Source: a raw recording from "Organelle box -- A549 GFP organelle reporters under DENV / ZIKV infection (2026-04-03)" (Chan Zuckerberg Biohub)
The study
Live A549 human lung adenocarcinoma cells, each well carrying one of six GFP-tagged organelle markers, were imaged in 3D every 6 h on a spinning-disk confocal in two uninfected wells, a Dengue-infected well and a Zika-infected well.

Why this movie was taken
It is one of 9 RPL36 fields from the Zika well, D4, in a collection that allows a marker to be compared across conditions; it was not chosen for what it shows. Left: GFP-tagged RPL36, a marker for ribosomes, as a maximum projection that may not span the cells' whole depth (grey, gamma 0.7, fixed contrast; brightest parts can saturate). Right: one plane of label-free phase, reconstructed from brightfield. 0.352 µm per pixel. Only 4 frames, at 0, 6, 12 and 18 h after the first; filming began a few hours after virus was added, exact delay and dose not given. No channel reports which cells are infected. Cells can move, divide or detach unseen between frames. Bleaching, drift and focus are uncorrected. Fields of one well may overlap and are not independent replicates.

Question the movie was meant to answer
In a Zika-exposed well, do the distribution and brightness of the RPL36 signal, and the shape and number of the cells, change over 18 h, and if so how?

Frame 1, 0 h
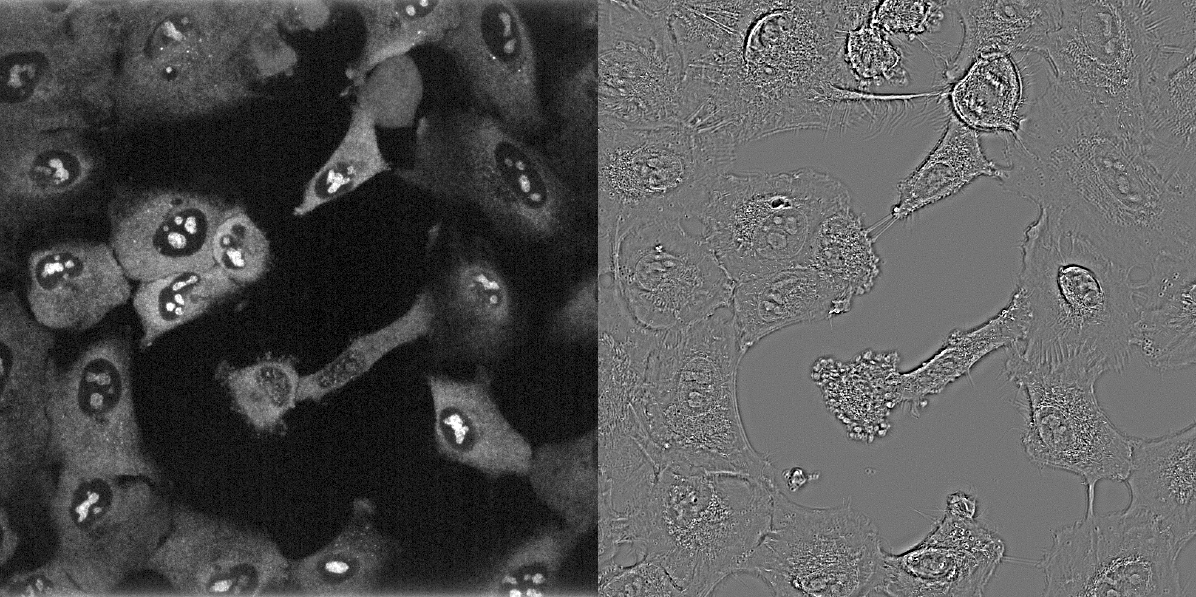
These A549 lung carcinoma cells are running an ordinary-looking ribosome production line. RPL36 is a large-subunit protein: it is made in the cytoplasm, imported into the nucleus and built into pre-60S particles in the nucleolus, which are then exported to join translating ribosomes. The marker shows both ends of that route, with intense, lobed nucleoli, a dark nucleoplasm and a diffuse cytoplasmic pool that differs in brightness between cells.

Zika must use these ribosomes, because its RNA genome is translated at the ER, where it also replicates. In other work Zika capsid enters nucleoli (PMC5709411), and infection can repress host translation (PMC5225315) and eventually kill cells. The experiment asks whether RPL36 or the cells change in step with this.

Most cells are spread and attached around a cell-free gap, with no obvious mass death. A rounded cell at the gap's upper edge is dividing: RPL36 is near-uniform because the nucleolus has disassembled, and phase shows two parallel plates about 13 µm apart, as separating chromosomes do in anaphase. Two adjoining cells in the gap have speckled nuclei without large nucleoli; they are probably new daughters rebuilding them, although nucleolar stress could look similar, and one has a blebbed edge. A small cell beside the gap already has a nucleus split into RPL36-poor lobes, and a neighbour's is deeply indented. Nothing here identifies infected cells, and virus was added hours ago, so this is not an uninfected baseline.

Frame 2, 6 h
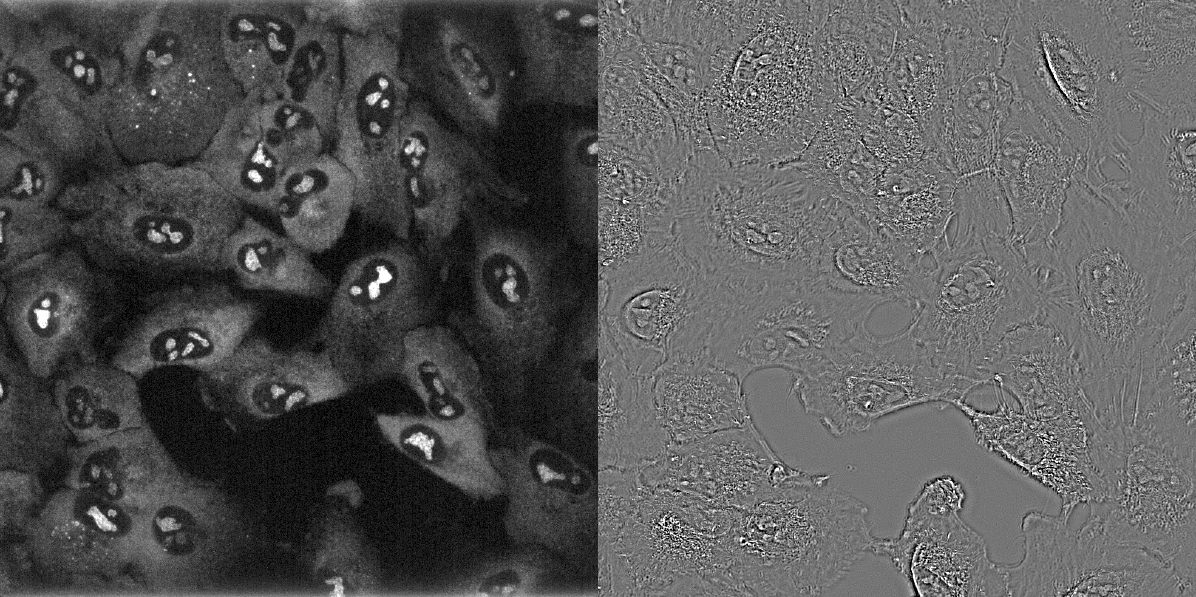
The sheet is still closing its gap and keeping ribosome assembly running, with no sign of collapse. Cells have spread and moved into most of the upper gap, and more nuclei are in view. Division and migration could both contribute, but 6 h is too long to trace individuals. Neither the rounded cell nor the two speckled nuclei can be found now; nearly all clear nuclei hold bright, lobed nucleoli. This fits completed mitosis and nucleolar rebuilding better than lasting nucleolar stress, without proving it. Cytoplasmic RPL36 looks dimmer in several newly flattened cells, probably because they are thinner, so it need not mean ribosome loss.

Several nuclei are now indented or paired with a small dark lobe, and in two neighbours near the centre brighter RPL36 cytoplasm sits beside the indentation. In other work, Zika builds ER replication sites next to the nucleus and can deform it, so these cells could be infected. However, a lobed nucleus was already present at 0 h, and crowding or cancer-cell nuclear irregularity could explain it.

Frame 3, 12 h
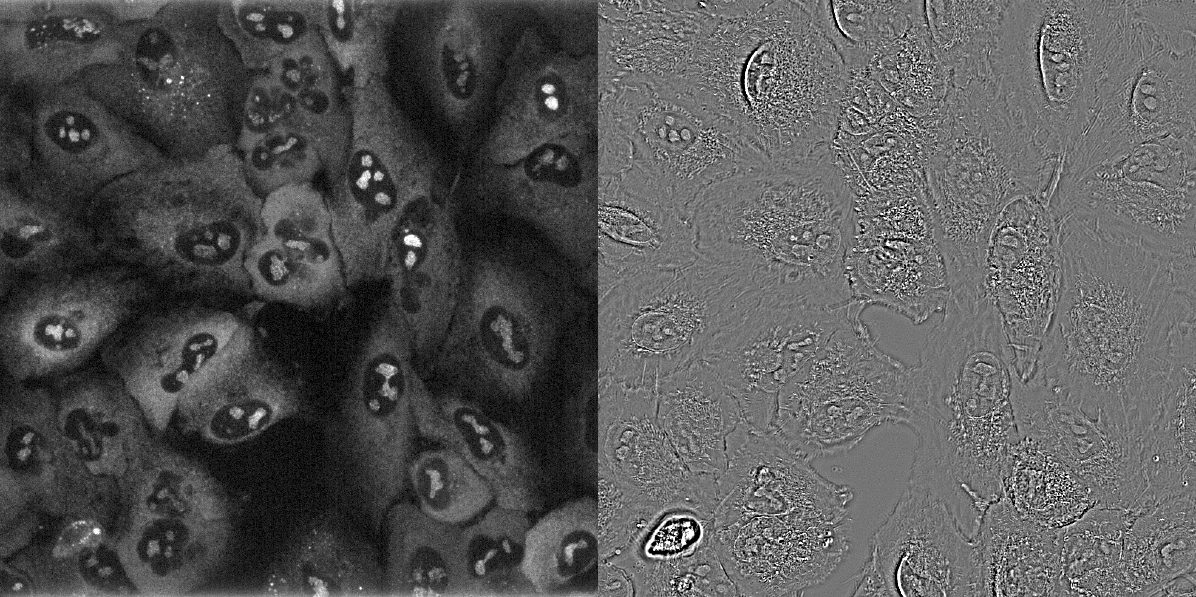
Cells are still assembling ribosomes and closing the gap, but nuclear architecture is now abnormal in more of them. One cell, probably the one that had a dumbbell-shaped nucleolus with a separate spot at 6 h, has advanced about 34 µm into the gap if the match is right. Its nucleolus is dimmer but similarly shaped, so this could reflect focus or cell flattening rather than lost assembly.

In a cluster above the gap, and in a cell beside it, rounded compartments poor in RPL36 crowd the main nucleus. Lobed or scalloped nuclei also appear in several cells left of and below the gap. Another nucleus at the gap has a bulb joined by a neck, and its concave side faces a rounded, granule-ringed patch of cytoplasm. Compartments containing nucleolus-like bodies are probably nuclear lobes. Empty ones could be lobes, micronuclei or swollen ER vacuoles, which Zika causes in other work (PMC6971992). This strengthens the suspicion of infection, but without a DNA or viral marker abnormal division remains possible.

At lower left, one cell is now compact and highly refractile, with bright, patchy RPL36 and no clear nucleus. It is probably dying, though mitosis is not excluded. Most neighbours remain attached, so any death is sparse.

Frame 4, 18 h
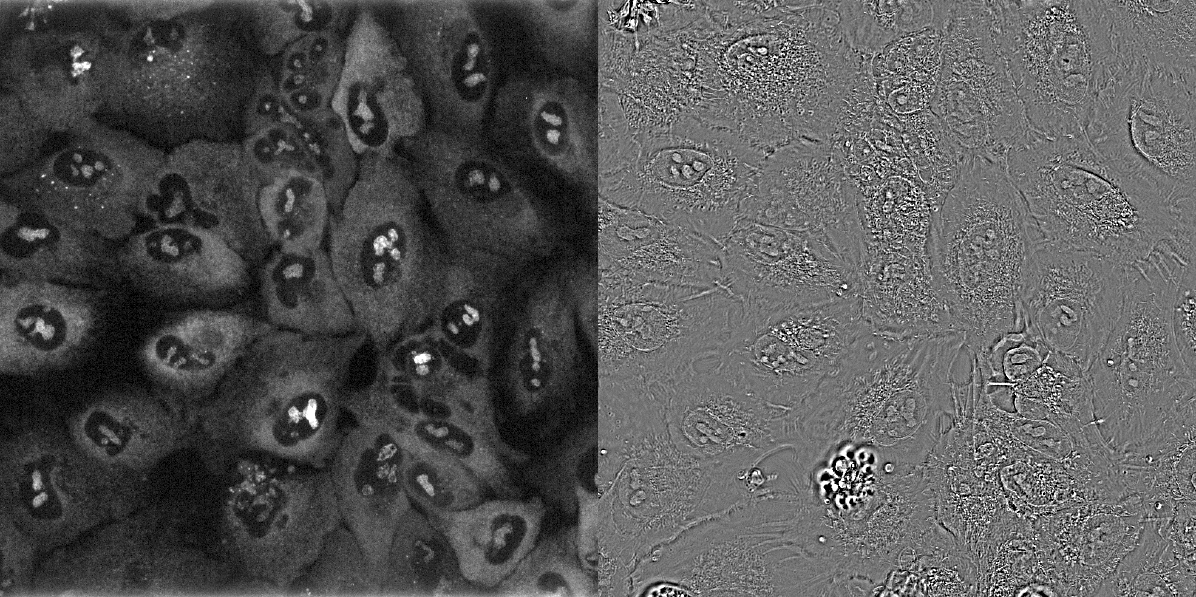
Cells have nearly closed the gap, leaving small slits between neighbours, and most still hold bright nucleoli and cytoplasmic RPL36, so ribosome content has not collapsed. That does not exclude translational repression, because ribosomes are long-lived. A probable gap-edge cell's paired nucleoli are brighter than before, which argues against uniform bleaching or nucleolar loss.

Nuclear deformity persists in a subset. The cluster above the former gap now holds a chain of small compartments, many with their own nucleolus-like body, which favours nuclear lobes or micronuclei over ER vacuoles there. Near the gap's right side, another group has mostly empty compartments, as poor in RPL36 as nucleoplasm but not as dark as the open slit; vacuoles remain possible. One kidney-shaped nucleus, probably the bulb-and-neck nucleus of 12 h, cups a round zone with a paler centre and an RPL36-brighter rim peaking about 5 µm out, ringed by granules in phase. In other work Zika gathers ER into a large toroidal replication compartment beside the nucleus (PMC13517270), and in A549 cells its replication vesicles cluster on one side of it (PMC13288479). This zone fits such a compartment, but an ordinary centrosome and Golgi region could look similar, and infection is unproven.

One cell has probably died by apoptosis: refractile, grape-like fragments with speckled RPL36 overlie or adjoin an attached cell. A second patch of refractile, RPL36-bright fragments is cut off by the upper left corner, so another cell has probably died there. The compact cell from 12 h is no longer identifiable, so its fate, and any link to these fragments, is unknown. Visible death remains sparse.

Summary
These A549 cells make RPL36 in the cytoplasm, build it into large ribosomal subunits in the nucleolus and export those for translation, including, in infected cells, translation of Zika's genome. At 0 h, bright nucleoli and diffuse cytoplasmic RPL36 mark both ends of this route. A rounded cell without a visible nucleolus was in anaphase, and an adjoining pair with speckled nuclei were probably new daughters. A few nuclei were already lobed or indented. By 6 h the cells had spread into much of the gap, and nearly all clear nuclei had large nucleoli. At 12 h a cluster above the gap held crowded, RPL36-poor nuclear compartments, other cells had lobed nuclei, and a compact, refractile cell was probably dying. By 18 h only slits remained between neighbours. The cluster held a chain of small compartments, many with nucleolus-like bodies, while another group held mostly empty ones. One kidney-shaped nucleus cupped a round zone with an RPL36-brighter rim. One cell, probably two, had fragmented by apoptosis. Most cells remained attached, with bright nucleoli throughout.

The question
The movie answers this partly. RPL36 kept its nucleolar and cytoplasmic pattern in most cells at every time. Nucleolar brightness showed no sustained loss, and it was similarly steady in three uninfected fields filmed the same way, but flattening, focus, bleaching and saturation prevent measurement of ribosome content. Cell shape changed as the clear cell-free area fell from about 8,500 µm² at 0 h to 2,700 at 6 h, 900 at 12 h and no measurable patch at 18 h. Uninfected cells also filled their gaps, so this is not a Zika effect. More nuclei came into view, though division, migration and field drift cannot be separated. Deformed nuclei became more prominent from 6 to 18 h, and probable death was sparse (12 and 18 h). By eye, deformed nuclei are commoner here, and far commoner in another Zika field, than in the uninfected fields, where a few also occur. That makes infection a plausible cause, but cell density differs between fields, infected cells are unmarked, and the first frame follows virus addition.

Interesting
1. Many small compartments in the 12 and 18 h cluster hold nucleolus-like bodies. They are probably nuclear lobes or micronuclei carrying ribosomal DNA, from either abnormal division or nuclear deformation (moderate confidence). DNA, lamin and rDNA labelling, with viral antigen and filming every few minutes, would separate these from vacuoles and show their origin.

2. A large cell near the upper left, probably the same one throughout, carries cytoplasmic RPL36 puncta, clearest from 6 h. A few other cells here, and one in an uninfected field, have them too, so they are not specific to infection. They could be ribosomes in lysosomes, protein aggregates or autofluorescence. Stress granules are less likely, because they typically exclude large subunits (low confidence). LAMP1 and G3BP1 staining, an untagged control and autophagy inhibition would test this.

3. Brighter RPL36 cytoplasm sits beside some indented nuclei at 6 h, and at 18 h one kidney-shaped nucleus cups a paler round core with a brighter rim. Similar round zones beside lobed nuclei occur at 18 h in two other Zika fields, and none as clear was seen in three uninfected fields. In other work Zika's replication compartment is a ring of gathered ER beside the nucleus (PMC13517270), which could look like this; an enlarged centrosome and Golgi region or thicker cytoplasm could too (low to moderate confidence). Labelling double-stranded RNA, NS3, ER and centrosomes, with a volume marker, would distinguish them.

